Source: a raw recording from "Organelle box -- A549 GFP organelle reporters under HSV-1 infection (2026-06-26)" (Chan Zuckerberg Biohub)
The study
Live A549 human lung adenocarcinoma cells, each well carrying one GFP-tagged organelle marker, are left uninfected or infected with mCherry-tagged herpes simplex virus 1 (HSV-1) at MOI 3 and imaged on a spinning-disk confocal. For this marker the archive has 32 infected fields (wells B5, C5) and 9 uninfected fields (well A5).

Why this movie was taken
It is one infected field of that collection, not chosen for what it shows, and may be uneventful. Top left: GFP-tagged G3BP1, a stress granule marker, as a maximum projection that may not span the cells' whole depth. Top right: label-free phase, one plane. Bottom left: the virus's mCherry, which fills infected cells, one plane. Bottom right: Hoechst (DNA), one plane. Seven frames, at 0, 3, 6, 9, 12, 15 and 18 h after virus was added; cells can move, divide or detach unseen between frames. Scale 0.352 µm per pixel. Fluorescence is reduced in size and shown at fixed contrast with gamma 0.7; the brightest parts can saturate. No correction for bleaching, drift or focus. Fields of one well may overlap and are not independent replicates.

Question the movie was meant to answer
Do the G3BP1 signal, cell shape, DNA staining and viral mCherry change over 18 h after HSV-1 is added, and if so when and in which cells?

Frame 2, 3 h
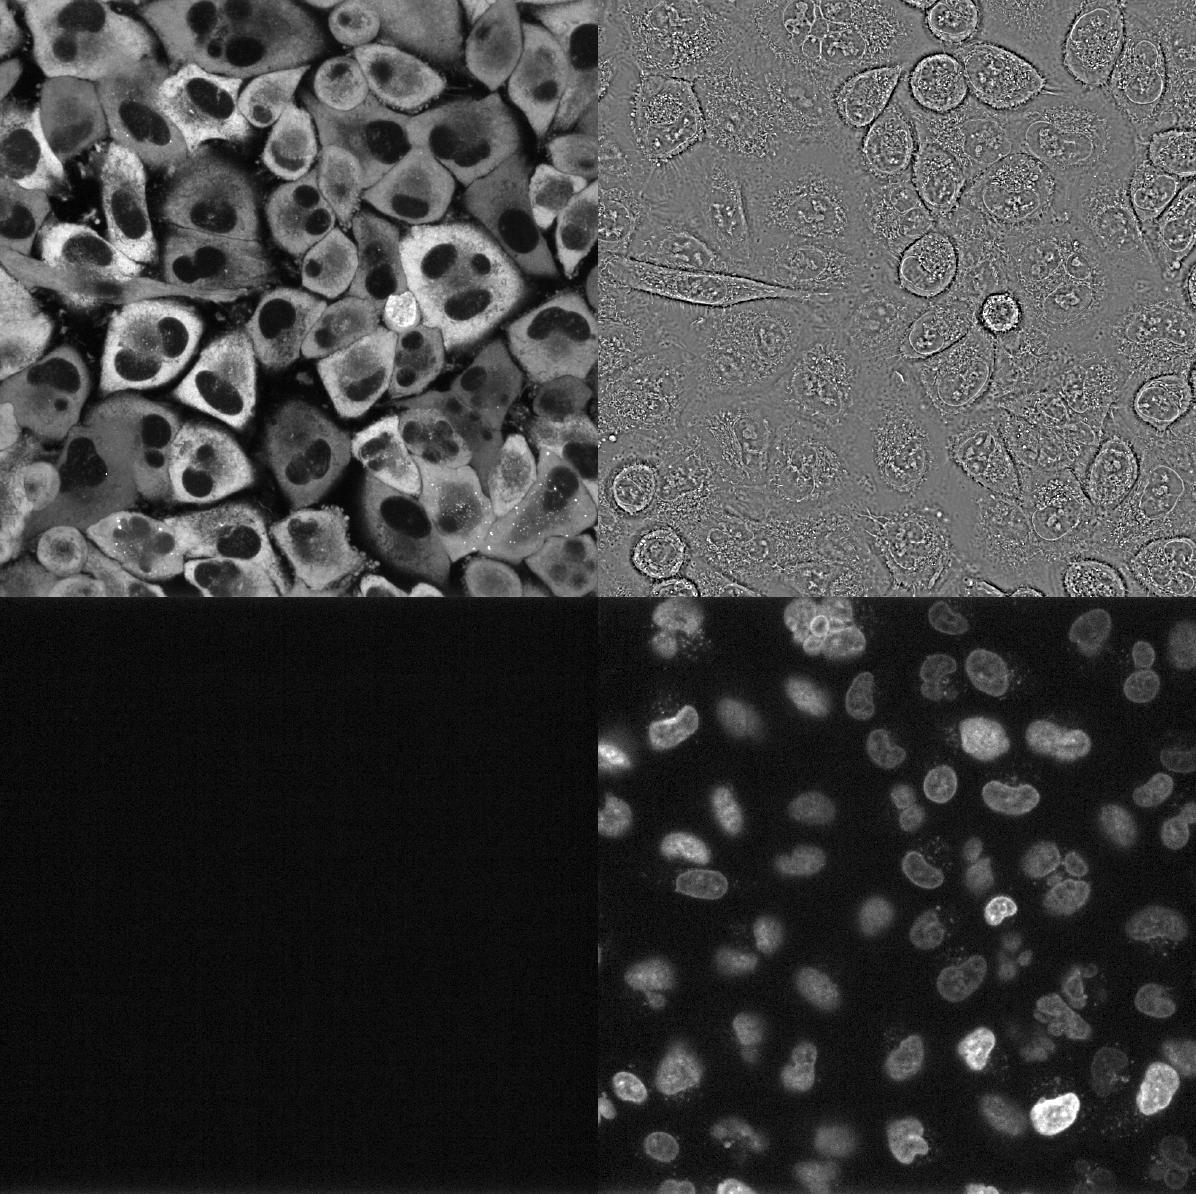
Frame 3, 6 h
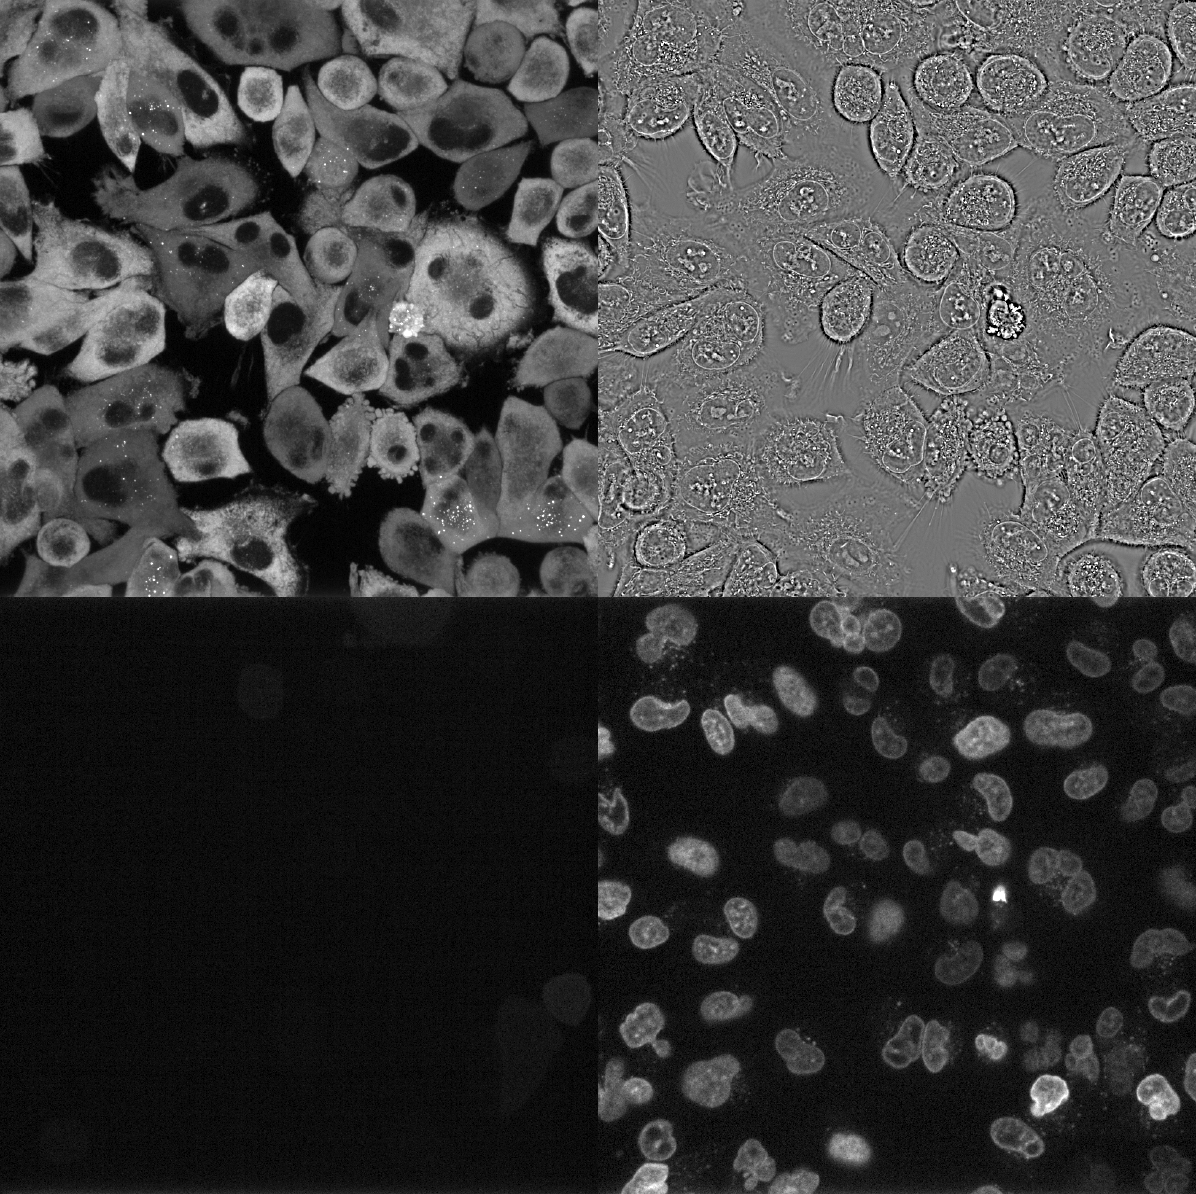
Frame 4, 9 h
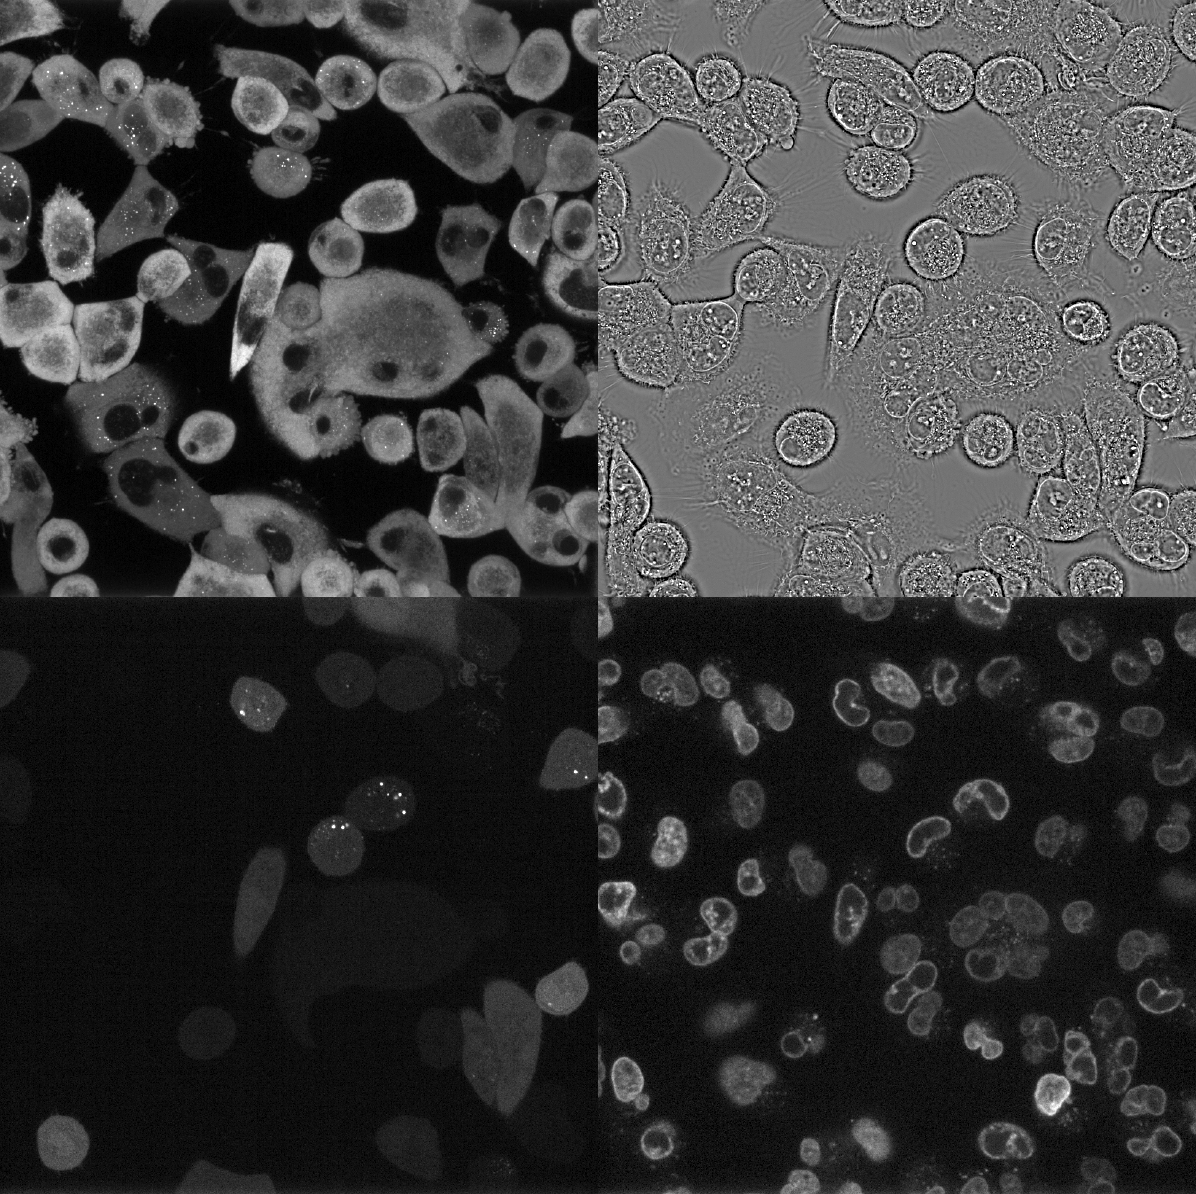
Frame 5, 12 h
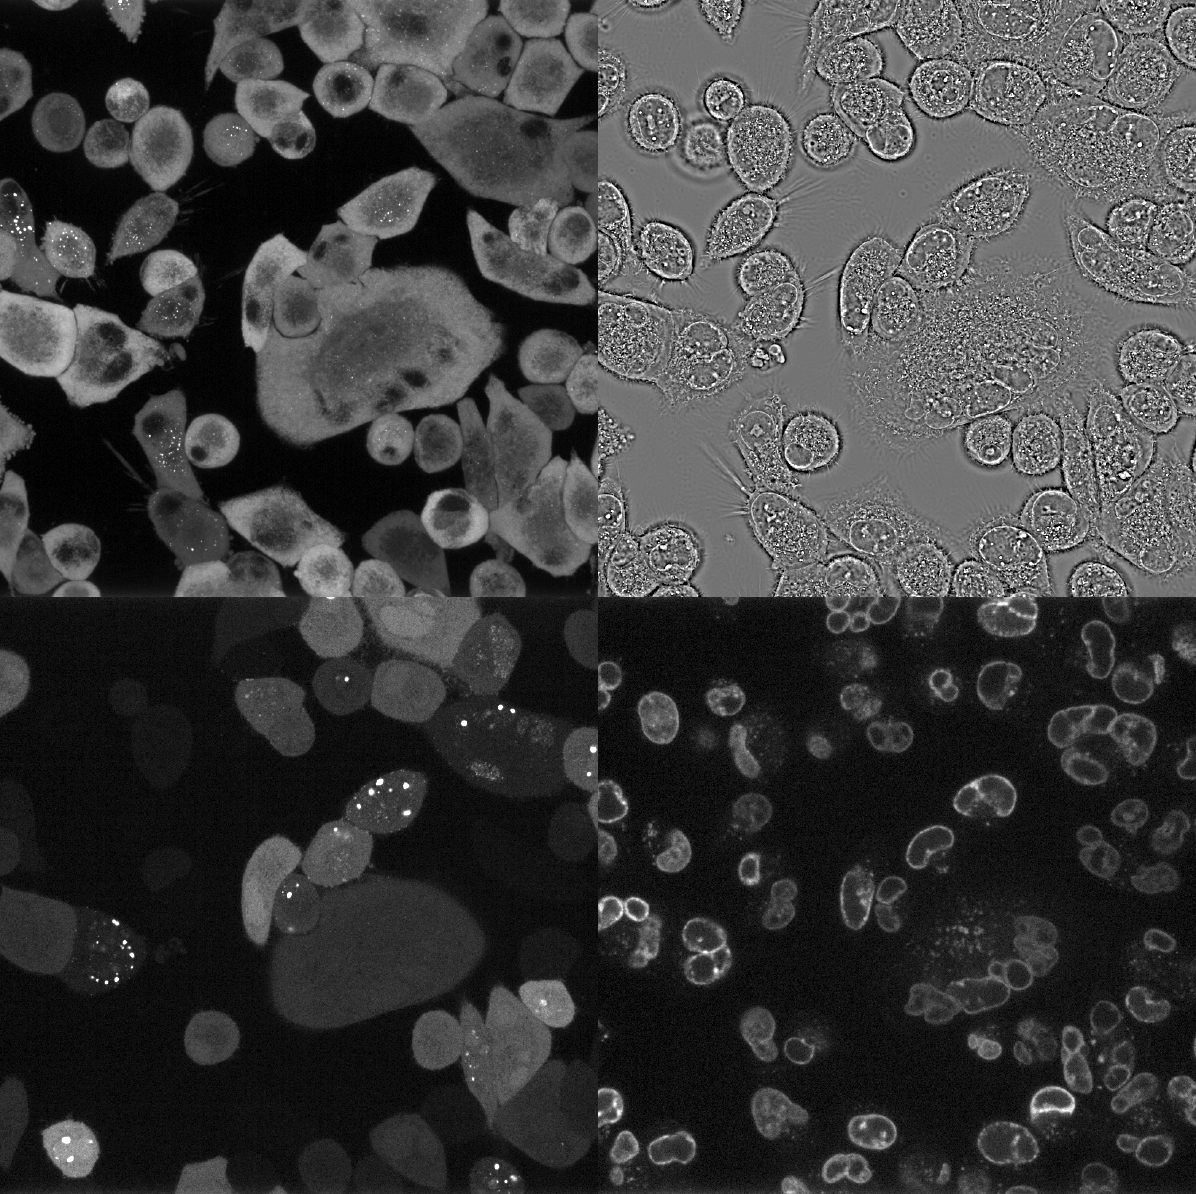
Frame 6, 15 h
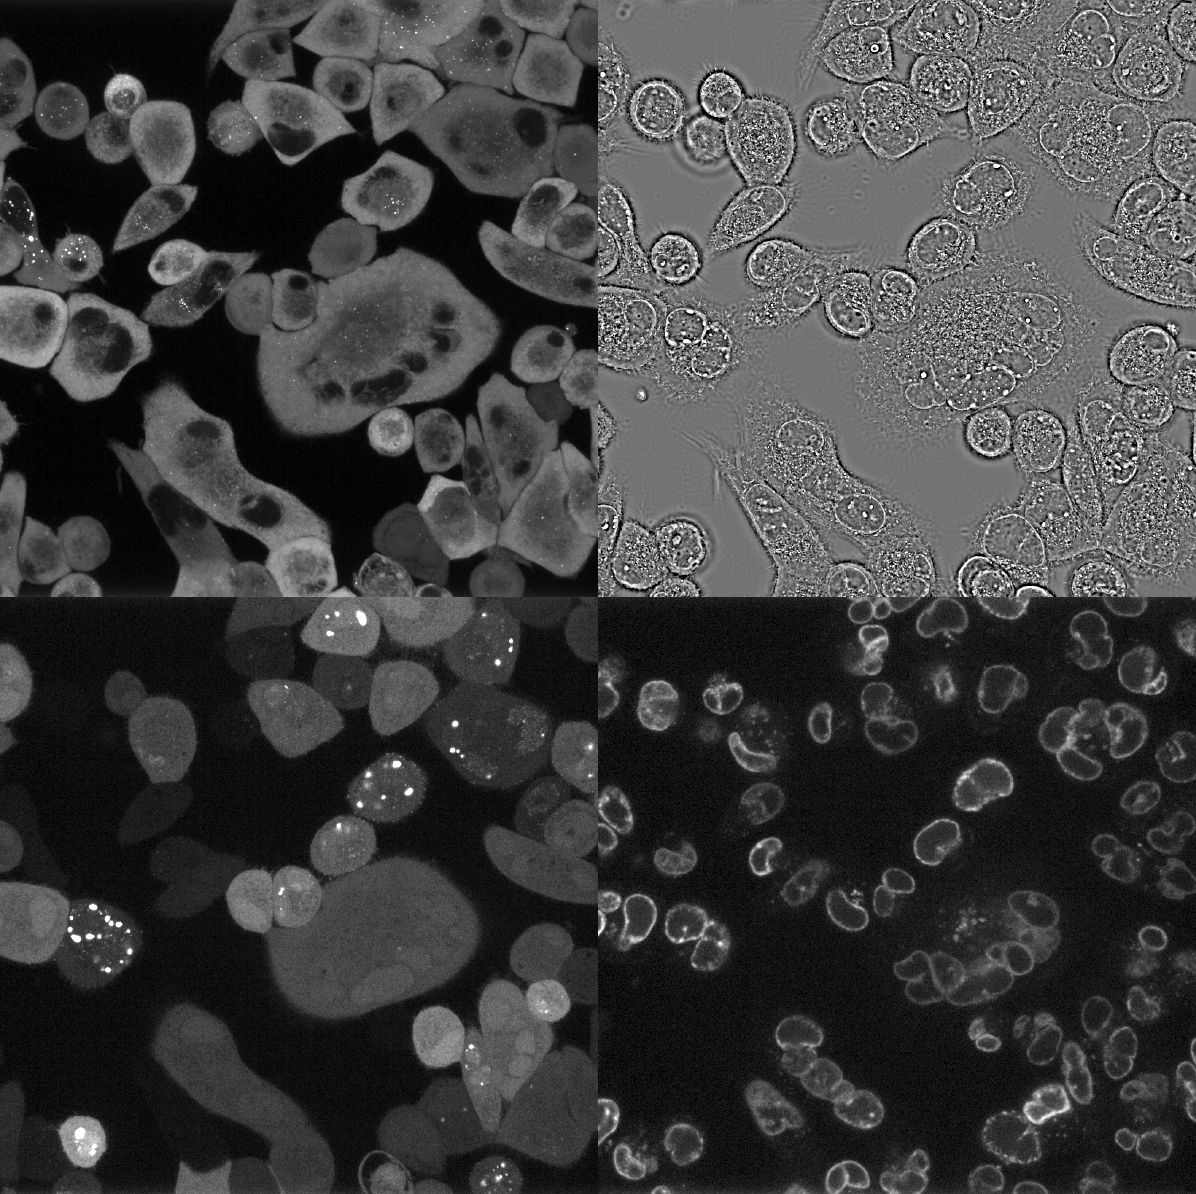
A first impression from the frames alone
The G3BP1 puncta may be RNase L-dependent bodies rather than classical stress granules. The frames show small, separate, fairly round puncta scattered in a cytoplasm that stays strongly diffuse, in only some cells, and in some cells they last for hours. Other work in A549 cells found that double-stranded RNA can activate RNase L, which clears most mRNA and leaves small G3BP1-containing bodies that form without the usual eIF2α-driven granule assembly. This is an inference, but it offers a route to puncta that viral PKR antagonists would not be expected to block directly. It could help explain puncta in strongly mCherry-positive cells. Viral host shutoff by vhs could also remove mRNA and shift condensates toward this form. Classical granules of low abundance remain possible.

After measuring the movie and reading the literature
Infected cells form small, unidentified G3BP1 dots
In all four herpes-infected movies checked, and at most as isolated patches in two uninfected ones, some lung cells form clusters of tiny bright dots of a stress-granule protein; the movies cannot tell whether these are ordinary stress granules or the smaller bodies made when the antiviral enzyme RNase L destroys messenger RNA.

The decisive tests come first: nothing in these movies reports RNA decay, PABPC1, TIA1, poly(A) RNA or RNase L, so the proposed identity is untested. G3BP1 is normally spread through the cytoplasm. When translation stops through eIF2-alpha phosphorylation it gathers into stress granules; when RNase L destroys most mRNA, A549 cells form smaller G3BP1 bodies (RLBs) without PKR.

The dots are real. They lie in a minority of cells whose remaining G3BP1 stays diffuse, at the places named. Clustered dots numbered 0 and 2 at 0 and 3 h and 25-81 from 6 h. All 4 infected fields opened show them; neither of 2 uninfected fields is comparable (0-6 per frame). Without the clustering rule, which was chosen after seeing the data, all 16 infected frames at 9-18 h still exceed the control maximum of 9.5 per 100,000 cell pixels, two of them in B_5_6 barely (9.6 and 10.7), and B_5_6 at 6 h does not. Cruder counters separated the groups poorly or in reverse. All controls come from one well.

Viral mCherry does not explain them: mCherry peaks coincide with 18.0% of dots and 19.9% of shifted positions. Maximum projection can pile up dots and shows more depth in rounded cells, but controls are projected alike and spread infected cells have dots.

They are small: median 3 pixels at half height, against 12-13 for a synthetic 1.4 µm disc. Roundness is beyond this sampling. Small size favours RLBs, yet stress granules can be 0.1-2 µm, and adenovirus delta-E4 makes RLB-like granules in A549 even without RNase L. Shape cannot name the pathway.

Of 64 granule groups at 9-18 h, 44 lie below the frame's median mCherry, against 41% of 1346 detectable random positions; 20 lie above. This weakens the reader's emphasis on strongly mCherry-positive cells without excluding such cells. Groups repeat between frames, so no significance is claimed, and either pathway or later infection predicts it.

The nearest result is live GFP-G3BP1 HT1080 cells, where replicating HSV-1 induced granules through cGAS-STING-PERK at 24-36 h. It offers a route not dependent on PKR, so RNase L need not be invoked. It also raises vhs RNA fragments as a possible inducer. Left as new is only the setting: A549, MOI 3, small dots by 6 h.

My judgement: stress granules 50%, RLBs 25%, RLB-like bodies without RNase L 20%, artefact 5%. PABPC1 and TIA1 staining, cycloheximide and RNase L or PKR knockouts would decide.

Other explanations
1. RNase L-dependent bodies (the first reader's idea), about 25%. For: uniformly small puncta; A549 cells make small, spherical RLBs independent of PKR and p-eIF2-alpha (PMC7008361; PMC11234502). Against: no readout of RNA decay or RNase L here; none of the literature found shows RLBs or RNase L activation in wild-type HSV-1-infected A549; vhs limits dsRNA (PMC6821131).
2. RLB-like granules needing neither PKR nor RNase L, or remnants shaped by vhs mRNA loss, about 20%. For: adenovirus delta-E4 makes RLB-like G3BP1 granules in A549 that persist in RNase L and PKR/RNase L double knockouts (PMC13426940), so shape cannot assign RNase L. Against: HSV-1 vhs expressed alone depletes poly(A) RNA, while the granules are reported for the VZV and MDV homologues (PMC11083458).
3. Artefact or reporter aggregate, about 5%. mCherry bleed-through tested and not supported (18.0% vs 19.9% coincidence). Projection: GFP is a maximum projection, so it stacks puncta from several depths, keeps the brightest noise and shows more depth in rounded infected cells; it could inflate counts and hide overlaps, but controls are projected the same way and spread infected cells also have puncta. Size reduction and gamma affect apparent size and contrast alike in all movies. GFP-G3BP1 overexpression may lower the threshold for granules. Well effects cannot be excluded: all controls come from one well.

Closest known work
Nearest for virus and reporter: PMC13431489 (opened). Same: live GFP-G3BP1 cells, replicating HSV-1, granules in some cells. Differs: HT1080, MOI 1, rise at 24-36 h, identity tested (PERK inhibitor, STING knockout, cGAS inhibitor). Its discussion also suggests, untested, that vhs RNA fragments may induce granules as RNase L products do.
Nearest for the proposed mechanism: PMC7008361 (passages opened): RLBs in A549 after poly(I:C), with PKR, eIF2-alpha and RNase L tests; no HSV-1.
PMC13426940 (passages opened): RLB-like and SG granules in adenovirus-mutant-infected A549; RLB-like granules occur without RNase L; none with wild-type virus.
PMC4810271 (passages opened): review; no stress granules with HSV-1 F and KOS, late granules with vhs-defective HSV-1.
PMC11083458 (passages opened): vhs homologues by transfection.
PMC9327678 (passages opened): PABPC1 not in foci in HSV-1 vhs-GFP infection.
PMC6821131 (passages opened): vhs-null mutants trigger PKR and granules.
PMC11234502 (passages opened): SG versus RLB review.
PMC7307175 (not opened; abstract): RNase L products induce PKR-mediated granules, so the two are not exclusive.
Left as new: only the setting (A549, MOI 3, small puncta by 6 h).

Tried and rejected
First spot counter went the other way: controls scored 192-285 per 100,000 cell pixels and infected frames 129-215, because it counted texture and cell edges. Second (contrast >1, any size) separated the groups only partly: infected 15-41 at 6-18 h, controls 10-21 at all times. The clustered, compact version separates them but its rule was chosen after seeing the data; the compact version without clustering agrees except B_5_6 at 6 h, with 12 and 15 h marginal. Using shape to separate RLB from SG was rejected: puncta are 2-3 pixels across. Two searches for HSV and RNase L/OAS gave no direct report; Burgess and Mohr 2018 on vhs and stress granules is cited in a check but was not found in the open collection.

